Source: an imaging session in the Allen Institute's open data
# A motionless grating slowly draws a map across the inhibitory cells of visual cortex

A picture that does not move might be expected to fade from the visual cortex. Among the inhibitory neurons of this mouse, one part of it grew stronger. The animal was shown two patterns of horizontal stripes, one being the other turned upside down. Both earned the same reward, and both evoked a brief burst of activity. Then, over about six seconds in which nothing on the screen changed, the cells drew apart. Those on one side of a 400 µm patch of cortex came mostly to favour the first pattern, and those on the other side the second. Nearly two thirds of the cells distinguished the two, and the difference was about twice as large when the mouse had abandoned its task and was running.

Later stages of this training use briefly flashed pictures. This early stage leaves each picture up for many seconds, and so exposes a slow side of cortical inhibition. All measurements here come from one hour in one mouse.

## The circuit and the experiment

Primary visual cortex holds an orderly map of visual space. Its inhibitory neurons are known to fall into families with different jobs. Parvalbumin cells restrain the cell bodies of excitatory neurons, and somatostatin cells restrain their dendrites. VIP cells mainly inhibit other inhibitory cells, while neurogliaform cells, common near the surface, spread a slow inhibition around them.

In this adult female, inhibitory neurons of all families were made to express the calcium indicator jGCaMP8s. The families cannot be told apart here, so any assignment to one is a guess. Eight stacked planes, at logged depths of 51 to 269 µm in layers 1 and 2/3, were imaged about 11 times a second and held 780 cells. Activity is given as the percentage rise of fluorescence above baseline (ΔF/F), and differences as points on that scale.

A stationary grating switched between vertical and horizontal 284 times, staying up for a median of 9 s and as long as 46 s. Licking within about a second of a change earned water; 21 changes brought free water and are left out of the scores below. Each orientation came in two versions, half a turn apart. I call the horizontal ones A and B. The images themselves were not available, so their description follows the standard protocol, but a stationary grating turned upside down should differ only in where its bright and dark bars fall.

The mouse had partly learned the rule. In the first 23 minutes she mostly sat still and answered 62 of 71 changes (87%), where her spontaneous licking would have scored about 38%. She then alternated between working and running. In the last 20 minutes she mostly ran, and answered 2 of 112. She was still seeing the changes: on 72% of those she ignored while running, she abruptly cut her speed by more than half, against 10% at other moments. Below, "running" refers to 128 changes without licking, and "still" to 88 changes, most of them rewarded.

## Most cells report where the bars lie

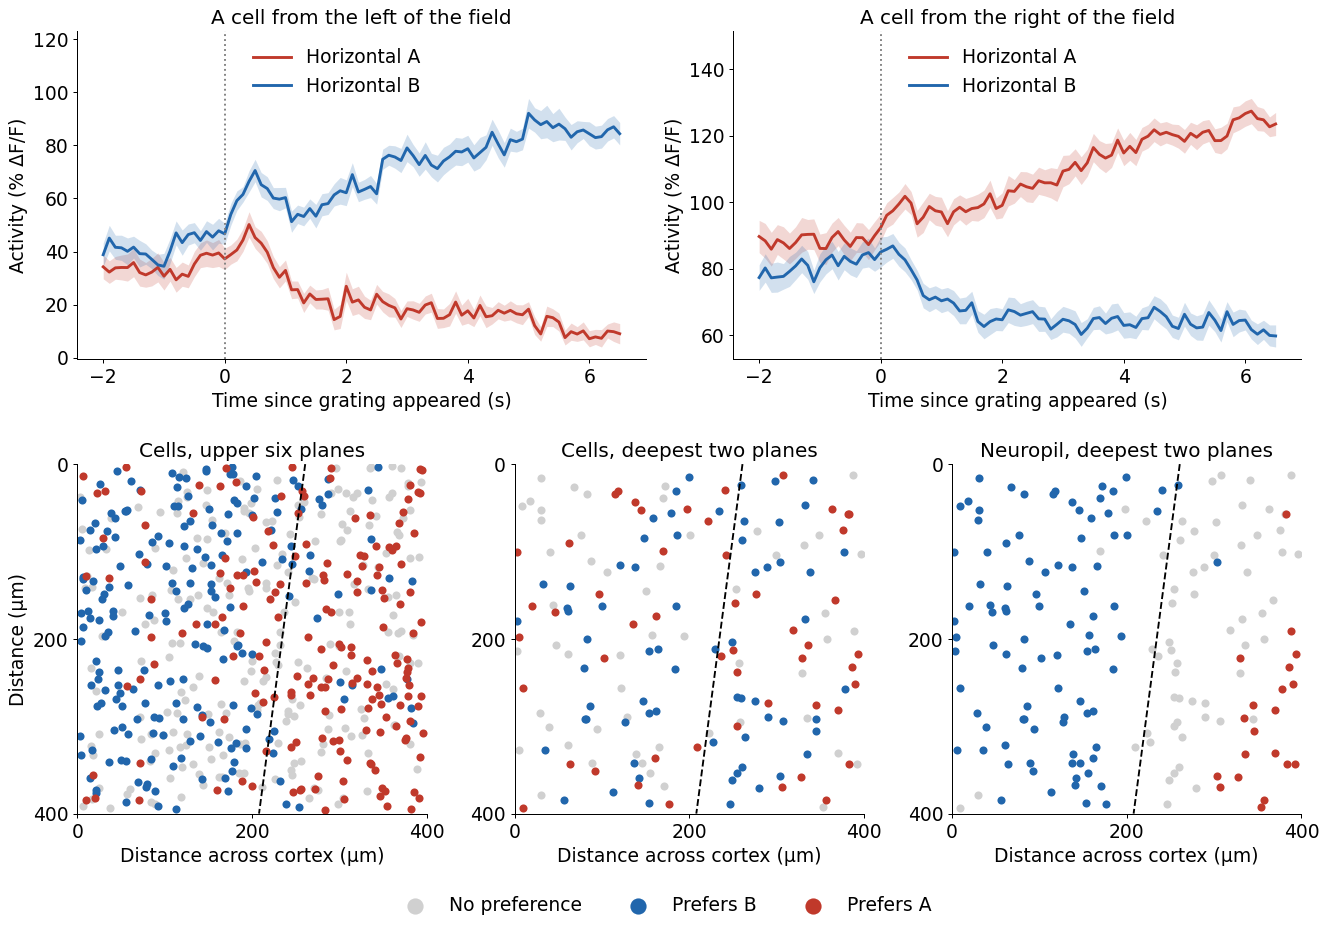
*Top: two strongly selective cells during running; shading is the standard error. Bottom: preferences seen from above, with the best straight border dashed. Neuropil is the mesh of fine processes around each cell; its glow has been subtracted from the cells' signals.*

Between 4.5 and 6.5 s after a horizontal grating appeared during running, 498 cells (64%) distinguished A from B. Of these, 229 preferred A and 269 preferred B, by a median of 20 points. Shuffling the grating labels usually left no selective cell at all. Fewer cells, 353 (45%), distinguished horizontal from vertical, which was the difference that the task rewarded.

The preferences were stable. They correlated at 0.80 between earlier and later trials, and 492 cells remained selective after allowing for speed, time in the session and the preceding grating. The population identified A or B correctly on every held-out trial, whether the mouse ran or sat. Because A and B pushed similar numbers of cells in opposite directions, the average of all cells showed almost nothing of this, and a general change in arousal is a poor explanation.

The vertical pair had a much weaker effect. It separated 176 cells during running and none during stillness, when the horizontal pair still separated 203. One guess involves the eyes. Head-fixed mice move them mainly horizontally (Meyer and colleagues, 2020, Current Biology), which would slide vertical bars across the retina but leave horizontal bars in place. This patch of cortex might also just happen to view a part of the screen where the vertical versions are similar. Eye position was not available to decide.

## The preferences form a map, which is weak among the deepest cells

In the upper six planes, cells preferring B lay mostly on one side of the field and cells preferring A on the other. A single straight border predicted the preference of 76% of the 381 selective cells there, and of 71 to 79% in each plane. None of 2,000 random rearrangements of the cells produced so strong a gradient. The preference for horizontal over vertical had no comparable gradient.

The likely cause is the ordinary map of visual space. Cells a few hundred micrometres apart look at different parts of the screen, so one group can face a bright bar while the other faces a dark one. Exchanging the bars would exchange their roles. Mouse visual cortex also contains patches that favour light or dark (Tring and colleagues, 2022, Nature Communications), and these could contribute. Whether brightness, darkness or a nearby edge is what drives the cells is unknown.

The two deepest planes were less orderly. Their cells were selective just as often (68%, against 63% above), but the border predicted only 51% of their preferences, although the neuropil around them still showed the map clearly. That figure depends on how much of the neuropil's glow is subtracted. With none removed, the border predicted 70% of deep preferences and 84% of upper ones, so the deep map is weaker but may not be absent. The selectivity itself is not borrowed background light: across all depths, the raw difference between A and B was about four times larger in selective cell bodies than in their surroundings. My guess is that the deeper planes hold more cells whose preferences are not set by the local signal.

## The map builds over seconds and collapses quickly

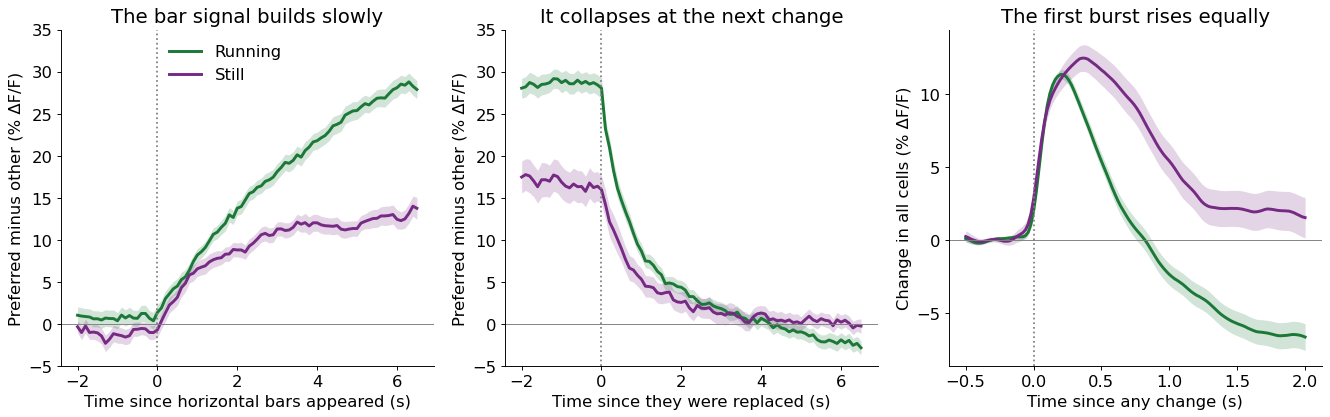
*Left and middle: the difference between each selective cell's preferred and other horizontal grating. Cells were chosen from running and still trials equally, and measured on other trials. Right: the response of all cells to a change.*

During running, the gap between a cell's preferred and other grating was about 5 points after half a second, 14 after two seconds and 28 after six. The earliest response already held enough information to identify the grating on 97% of trials, but it had no spatial order. The correlation between a cell's position and its preference grew from 0.02 in the first 0.4 s to 0.37 at around five seconds.

A sluggish indicator is unlikely to explain this growth. When the next grating arrived, the same signal in the same cells halved within 0.6 s, about three times faster than it had reached half height. Nor did the growth come from the mouse regaining speed after braking. On trials in which she held her speed or slowed, the gap still widened from 19 to 32 points between the third and sixth seconds.

The previous picture was not wholly erased. During the vertical grating that followed, the population still revealed whether A or B had come before on 91% of held-out running trials at 3 to 4 s, and on 75% at about 6 s. By then the original pattern had reversed slightly, by about 2 points, like a faint negative afterimage. That reversal did not appear in the still mouse, so it is tentative.

Local adaptation, in the retina, thalamus or cortex, could produce both effects. A strong initial response to all the edges would wear off and uncover a steadier signal about what lies at each location, and the adapted pathways would then take seconds to recover. This mechanism is a guess, and nothing here shows that the slow signal arises in the cortex itself.

## The slow signal doubles during running, but the first burst does not

Each change evoked a fast, widely shared burst. It raised activity in 625 cells (80%) and lowered it in 54 (7%). The population reached half its peak in roughly 60 ms, before the mouse braked and long before her typical first lick at 0.55 s. This timing fits direct visual drive.

The early size of the burst was remarkably constant. Over the first 0.3 s it averaged 10.6 points during running and 10.5 during stillness, although it started from three times as much background activity in the running mouse, and lasted longer in the still one, who usually went on to lick. It did not wane over the hour, and it was no larger after a long wait than after a short one. In the still mouse it was similar for answered and missed changes (10.7 and 9.0 points, not a reliable difference). The changes she ignored were thus reaching her cortex at about full strength. The constant average did conceal a trade among cells: 126 burst more during running, and 127 more during stillness.

The slow signal behaved quite differently. At around five seconds, the gap between preferred and other gratings was 27 points during running and 12 during stillness, when it grew only slowly after the third second. This was not drift over the session, since still trials gave 13 points early and 11 late. The two states also partly differed in which cells carried the signal, their preferences correlating at about 0.6.

Locomotion is known to increase the activity of several inhibitory families during visual stimulation (Pakan and colleagues, 2016, eLife). Here it seems to act mostly on what the circuit sustains, raising background activity at least as much as the slow signal. Perhaps cells held nearer their firing threshold can follow a weak, steady input. However, this mouse ran when she was not working and drank when she was still. Running, disengagement and the absence of reward cannot be separated.

## Some cells climb while others fade

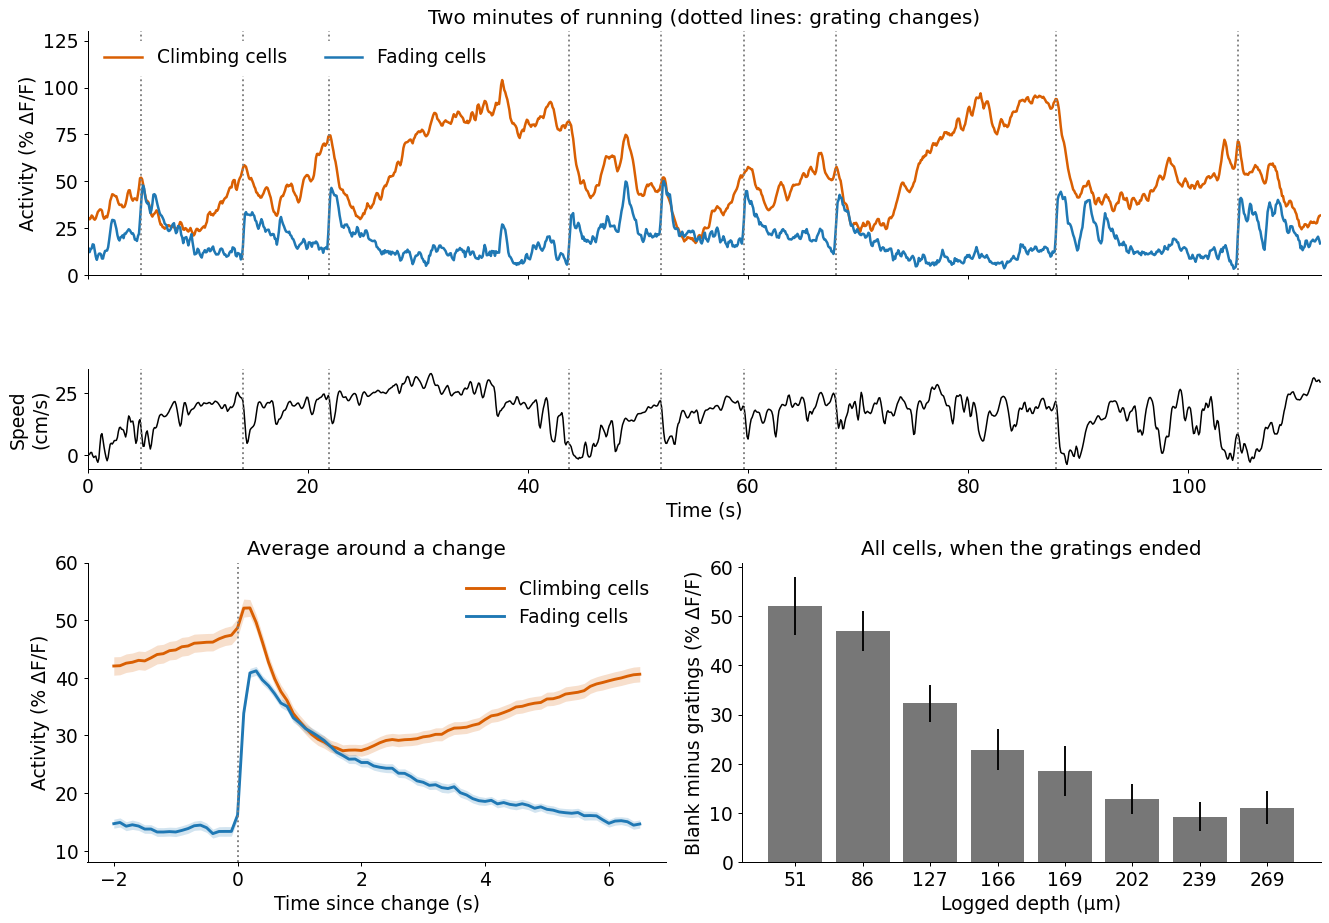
*Top: a stretch with especially clear climbs. Bottom left: running trials not used to choose the cells. Bottom right: the blank period at the end of the session, compared with the preceding minutes of running.*

Averaged over all four gratings, two groups moved in opposite directions as a picture aged. During running, 99 cells (13%) faded. They jumped by 26 points at a change and sank back over about six seconds. Another 229 (29%) climbed. These burst only weakly, by about 5 points, and then dropped from 46% to 29% ΔF/F before recovering to 39% at six seconds. When the grating stayed up long enough, they gained a further 11 points by ten seconds. The groups are probably ends of a continuum: across all cells, a larger burst went with less climbing (correlation −0.50).

Braking did not cause the drop. Most of it remained on the 16 changes at which the mouse hardly slowed, and 45 spontaneous brakings in front of an unchanged grating produced a small rise instead. Climbing did depend on her state, being absent over the same interval when she sat and drank. It also depended on the picture, since only about half of these cells climbed under all four gratings.

A rising signal before an event can look like anticipation, but a simpler reading is release from suppression. When the gratings ended and the mouse kept running, climbing cells rose from 24% to 60% ΔF/F, while fading cells stayed near 15%. A fresh grating seems to hold the climbing cells down, and an old one gradually loses that power. The lift on the blank screen was greatest near the surface, averaging 52 points in the top plane and 11 in the deepest, although climbing cells were least common in the top two planes. That comparison rests on one period of under 20 s.

In other work, VIP cells are suppressed by high-contrast gratings and have contrast preferences complementary to those of somatostatin cells (Millman and colleagues, 2020, eLife). In mice trained on this task, they also ramp up between familiar flashed images (Garrett and colleagues, 2020, eLife). I would guess that the climbers include VIP cells, released as somatostatin or parvalbumin cells fade. If so, such ramps need neither a blank gap nor a mouse that is working for reward. The two groups may also contribute to the weak deep map, where 26 of 36 selective climbers followed the border and only 9 of 26 selective faders did, though these are few cells.

## A few superficial cells prefer stillness

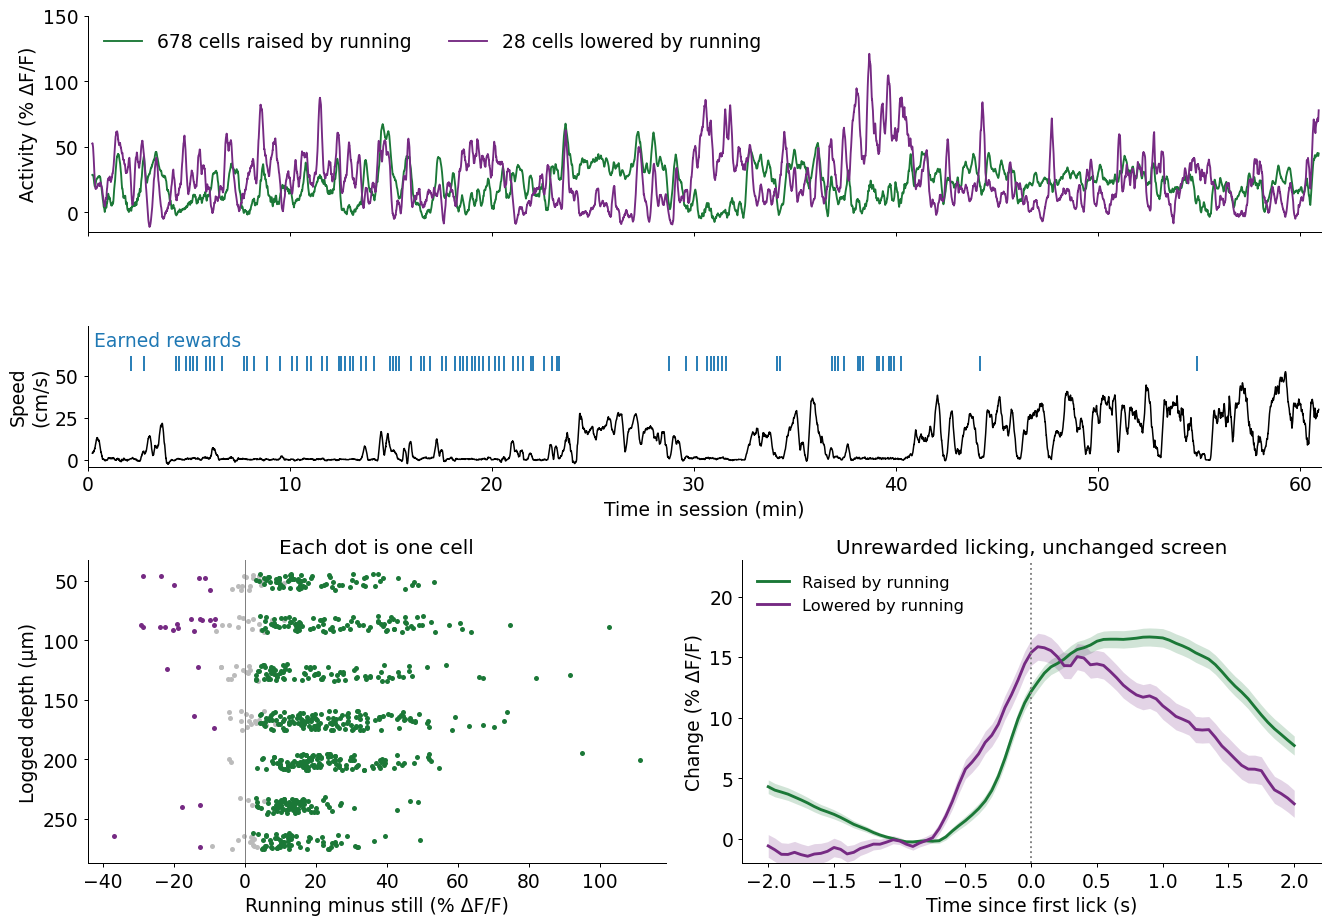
*Top: the two groups over the hour, above speed and earned rewards. Bottom left: the effect of running on each cell. Bottom right: both groups around spontaneous licking.*

Running raised the ongoing activity of 678 cells (87%), by a median of 19 points. Only 28 cells (4%) were reliably lowered, by a median of 15 points. Twenty of those lay in the top two planes, which held just 28% of all cells. They were most active during two spells, near 31 and 39 minutes, when the mouse stopped running and returned to the task.

Each cell's relation to running was a stable trait, correlating at 0.91 between the halves of the session, and it held when periods of licking were left out. In 23 of the 28 lowered cells, even the raw fluorescence fell while the surrounding neuropil brightened.

Other work finds that layer 1 VIP cells and one neurogliaform subtype are more active at rest, unlike their close relatives, and links such differences to receptors for acetylcholine (Bugeon and colleagues, 2022, Nature). Those types are plausible candidates for this shallow minority.

## Almost every cell stirs as a movement begins, and almost none ignores the screen

The mouse began 236 bouts of licking with no change on the screen and no reward. Around these, 732 cells (94%) became more active. The average rise of 15 points was larger than the visual burst, and it was half complete 0.16 s before her tongue touched the spout. It also favoured largely different cells: a cell's rise at licking said little about its visual burst (correlation 0.10 with the burst during running, 0.3 during stillness), although both measures were highly repeatable.

The rise probably marks the start of a movement rather than licking itself. Nearly every bout began with a jerk of the wheel, about 0.1 s before the first lick, and larger jerks from rest brought somewhat larger rises. On 29 occasions when she stirred from rest without licking, activity rose by 12 points, in much the same cells (correlation 0.8).

Even the cells that running suppressed joined in at licking, 26 of the 28. They led the running-activated cells by about 0.2 s. They also rose when she began to run, by 13 points over 38 starts, before sinking 13 points below their starting level about five seconds later. Starting to move and sustained locomotion therefore have opposite effects on these neurons. They may receive an early signal related to arousal or to preparing a movement, and then be inhibited by their neighbours once running is under way. Unmeasured face or eye movements could also contribute.

Very few cells were indifferent to the gratings. Sixty-four had no detectable fast response to a change in either state, but 49 of them responded over the following seconds. That left 15 cells (2%) with no detectable visual response, and most of those were driven by running. Cells that never lit up could have escaped detection altogether. Among those that were seen, most of the apparently unresponsive cells simply needed the picture to stay up for longer.

